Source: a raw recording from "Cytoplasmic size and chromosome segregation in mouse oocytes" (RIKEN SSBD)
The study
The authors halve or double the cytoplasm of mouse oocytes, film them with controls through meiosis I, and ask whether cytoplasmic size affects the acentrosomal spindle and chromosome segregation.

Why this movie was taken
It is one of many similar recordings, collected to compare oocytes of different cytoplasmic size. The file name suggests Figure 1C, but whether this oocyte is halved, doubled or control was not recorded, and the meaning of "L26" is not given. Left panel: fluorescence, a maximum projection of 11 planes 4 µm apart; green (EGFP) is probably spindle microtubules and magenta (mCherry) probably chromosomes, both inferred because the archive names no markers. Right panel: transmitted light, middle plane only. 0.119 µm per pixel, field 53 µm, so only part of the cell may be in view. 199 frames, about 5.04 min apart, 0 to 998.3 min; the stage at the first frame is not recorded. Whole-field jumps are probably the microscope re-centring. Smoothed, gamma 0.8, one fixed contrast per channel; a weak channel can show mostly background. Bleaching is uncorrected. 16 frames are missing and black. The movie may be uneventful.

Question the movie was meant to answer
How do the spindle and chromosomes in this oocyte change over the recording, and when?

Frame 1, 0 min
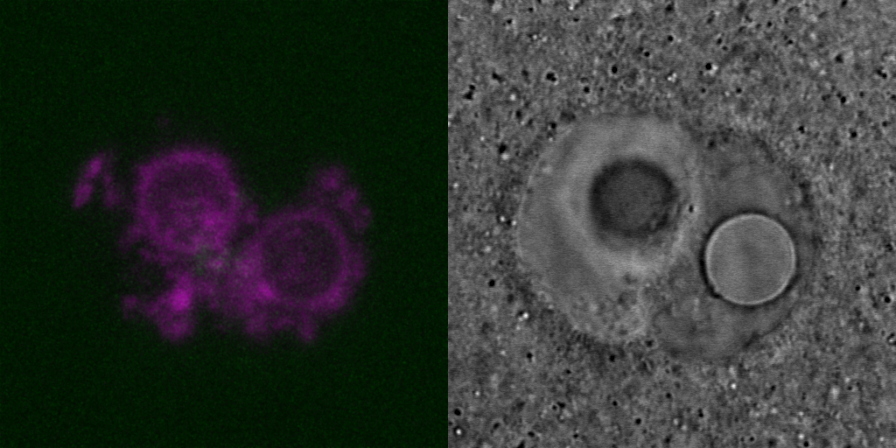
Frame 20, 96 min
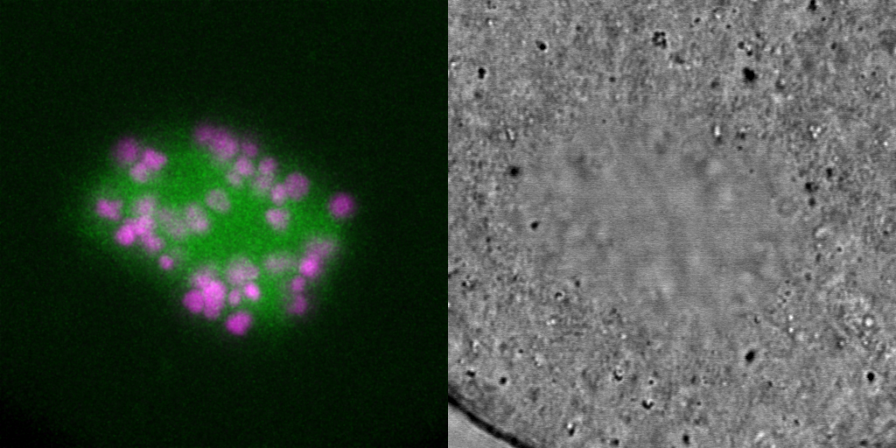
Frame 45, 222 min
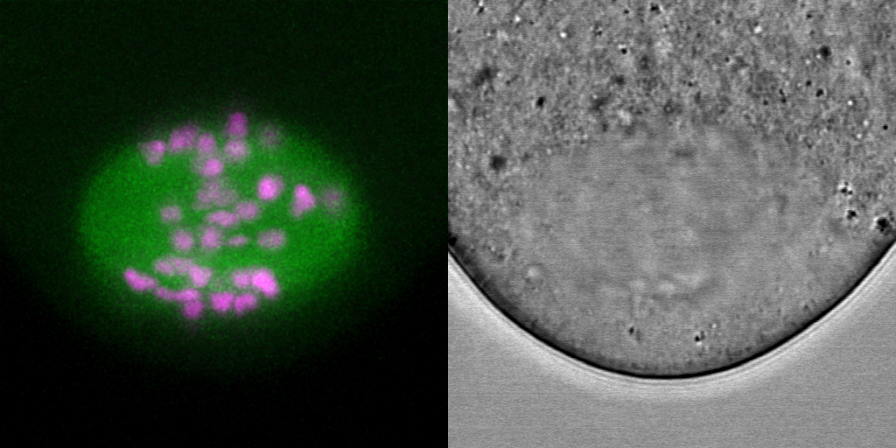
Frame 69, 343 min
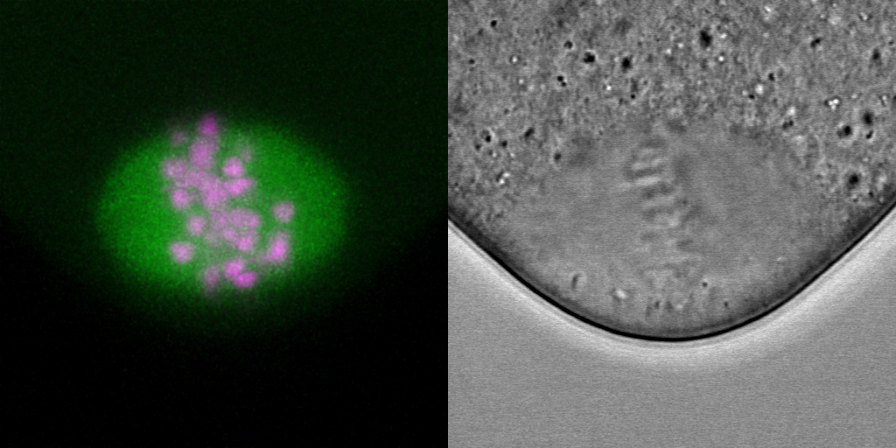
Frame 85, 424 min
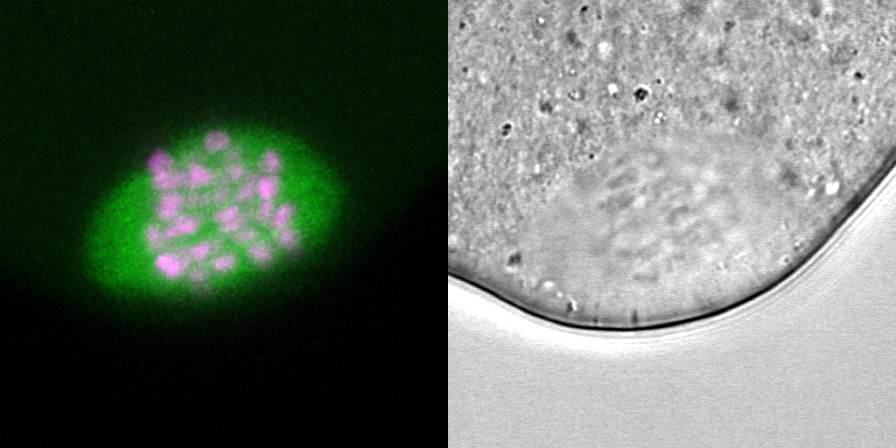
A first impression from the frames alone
Two nuclei in one cytoplasm start a single shared microtubule array from the place where they touched. Seen: a faint speckled haze of the probable microtubule marker lies at the nuclear contact before breakdown. After both envelopes vanish between 20 and 25 min, microtubules first brighten at 30-35 min as one focus midway between the clumps. They bridge both clumps by 55 min and form one mass by 81 min. Known: mouse organizing centres sit on the nuclear envelope and chromatin also nucleates microtubules, so two arrays could have formed first and fused later. Inference: organizing centres trapped at the contact decide that one spindle forms, before chromatin-driven assembly can build two. A pre-breakdown haze that predicts the later focus would make nuclear contact a switch between one and two spindles.

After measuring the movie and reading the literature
Two touching egg nuclei share one microtubule starting point
In one mouse egg cell holding two touching nuclei, the first bright microtubules appeared at one spot between them and a single spindle followed, but three one-nucleus eggs also started from one patch beside the nucleus, so this movie does not show that the contact decides how many spindles form.

The causal claim, that nuclear contact decides between one spindle and two, has no test here. It needs separated nuclei, a second touching pair, an organizing-centre label or ablation; none of the four movies opened has these.

What is seen, in one cell: two abutting germinal vesicles and about twice the resolvable chromosomes of three one-nucleus oocytes (33-37 against 13-21), so probably a fusion product. Before breakdown a faint patch of the probable microtubule marker lies where the nuclei meet, 11-19 SD above cytoplasm. A strip of about 9% of the nuclear area holds 41-78% of the excess signal; frame 3 is the weakest, below half. The patch nearly vanishes at breakdown (25 min). At 30-35 min one focus appears, 2.6-3.6 times brighter than any other patch. It lies 1.0-3.2 µm from the earlier haze, a match that 0.2-4.6% of envelope positions would give; the five frames are not independent. One mass exists by about 75-86 min.

Two results count against a special role for contact. First, the single origin is brief: weak outer patches exist from 30 min, both clumps carry microtubules by 40 min, and by 45 min the outer edge of the right clump matches the centre. Second, 3 of 3 one-nucleus oocytes also show a one-sided haze and then one dominant focus. The focus falls on the side of the last haze in 2 of 3. In L20 it differs by about 78° across a missing frame, and in L8 the haze drifted and was undetectable in two frames before breakdown. Prediction is therefore ordinary and imperfect.

My reading, about 70%: the known envelope-bound organizing centres (PMC4501430) lay at the contact in this cell, so the usual first burst fell between two chromosome sets. Whether both nuclei contributed, or whether the centres drew the nuclei together, is untested.

The projection could mislead: with 4 µm steps collapsed, a patch above or below the contact, or two foci stacked in depth, would look like one central focus. Five-minute intervals could hide two brief foci between 25 and 30 min. Gamma 0.8 distorts brightness ratios. None would create the haze itself, which is brighter than cytoplasm and has no bleed-through.

The nearest two-genome work is in bovine zygotes, where close pronuclei build two arrays that fuse and distant ones keep two spindles (PMC8563290). Closeness alone is thus a sufficient rival. What remains new is one instance of the other order, one focus first. The source abstract does not mention it; the full paper could not be read.

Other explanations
Not mutually exclusive.
1. Closeness alone: arrays on two close clumps would merge anyway. For: green on both clumps at 40 min, outer sites at 45 min; adjacent bovine pronuclei build two arrays that align and fuse. Against its being the whole story: the central focus comes about 10 min earlier. That it would suffice for one spindle: about 50%. Untested.
2. Only one nucleus carried a patch and it faced the other. The projection cannot assign it. About 25%.
3. Organizing centres or microtubules drew the nuclei together before filming, so haze position is cause and not result. Not excluded; about 25%.
4. Artefact (trapped cytoplasm, bleed-through, projection overlap). Haze is brighter than cytoplasm, nuclei are darker, the brightest chromatin gives almost no green. Below 5% for the signal itself. A patch above or below the contact would look the same in projection: about 15%.

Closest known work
Nearest for the haze and focus: PMC4501430 (opened, passages). In mouse oocytes organizing centres (3±2 near the chromosomes at first) are stretched along the nuclear envelope with microtubules before breakdown and are the source of those used after it. Same: envelope haze feeding the spindle. Differs: one nucleus.
Nearest for two genomes: PMC8563290 (opened, passages). Adjacent bovine pronuclei build two arrays, usually indistinguishable from one spindle at metaphase; distant ones (about 30-65 µm) keep two spindles. Differs: zygote mitosis with centrosomes; two arrays come first there, one focus first here.
PMC7253481 (opened, passages): same laboratory, EGFP-Map4 and H2B-mCherry, fusion of a GV with an MII oocyte; not two GVs.
PMC7864974 (opened, passages): microtubules and dynein move mouse pronuclei; organizing-centre removal does not stop it.
PMC12800424 (opened, passages): used to identify the source. PMC6071224 (opened, passages): review, no passage read on two nuclei.
Left as new: one instance of a first focus between two touching germinal vesicles.

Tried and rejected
Bleed-through, saturation, trapped cytoplasm. The idea that haze plus single focus is peculiar to nuclear contact: rejected, present in 3 of 3 one-nucleus movies. My own earlier wording that the focus is at least three times brighter than any other patch is corrected to 2.6 and 3.6 times. Angles about the chromatin centre are uninformative in the main movie because that point lies at the contact; replaced by the nucleolus-axis test. Nuclear circles and nucleoli were placed by eye. Chromosome peaks undercount overlaps. Ten searches found no mouse oocyte with two germinal vesicles followed from the first microtubules; the full source paper was out of reach.

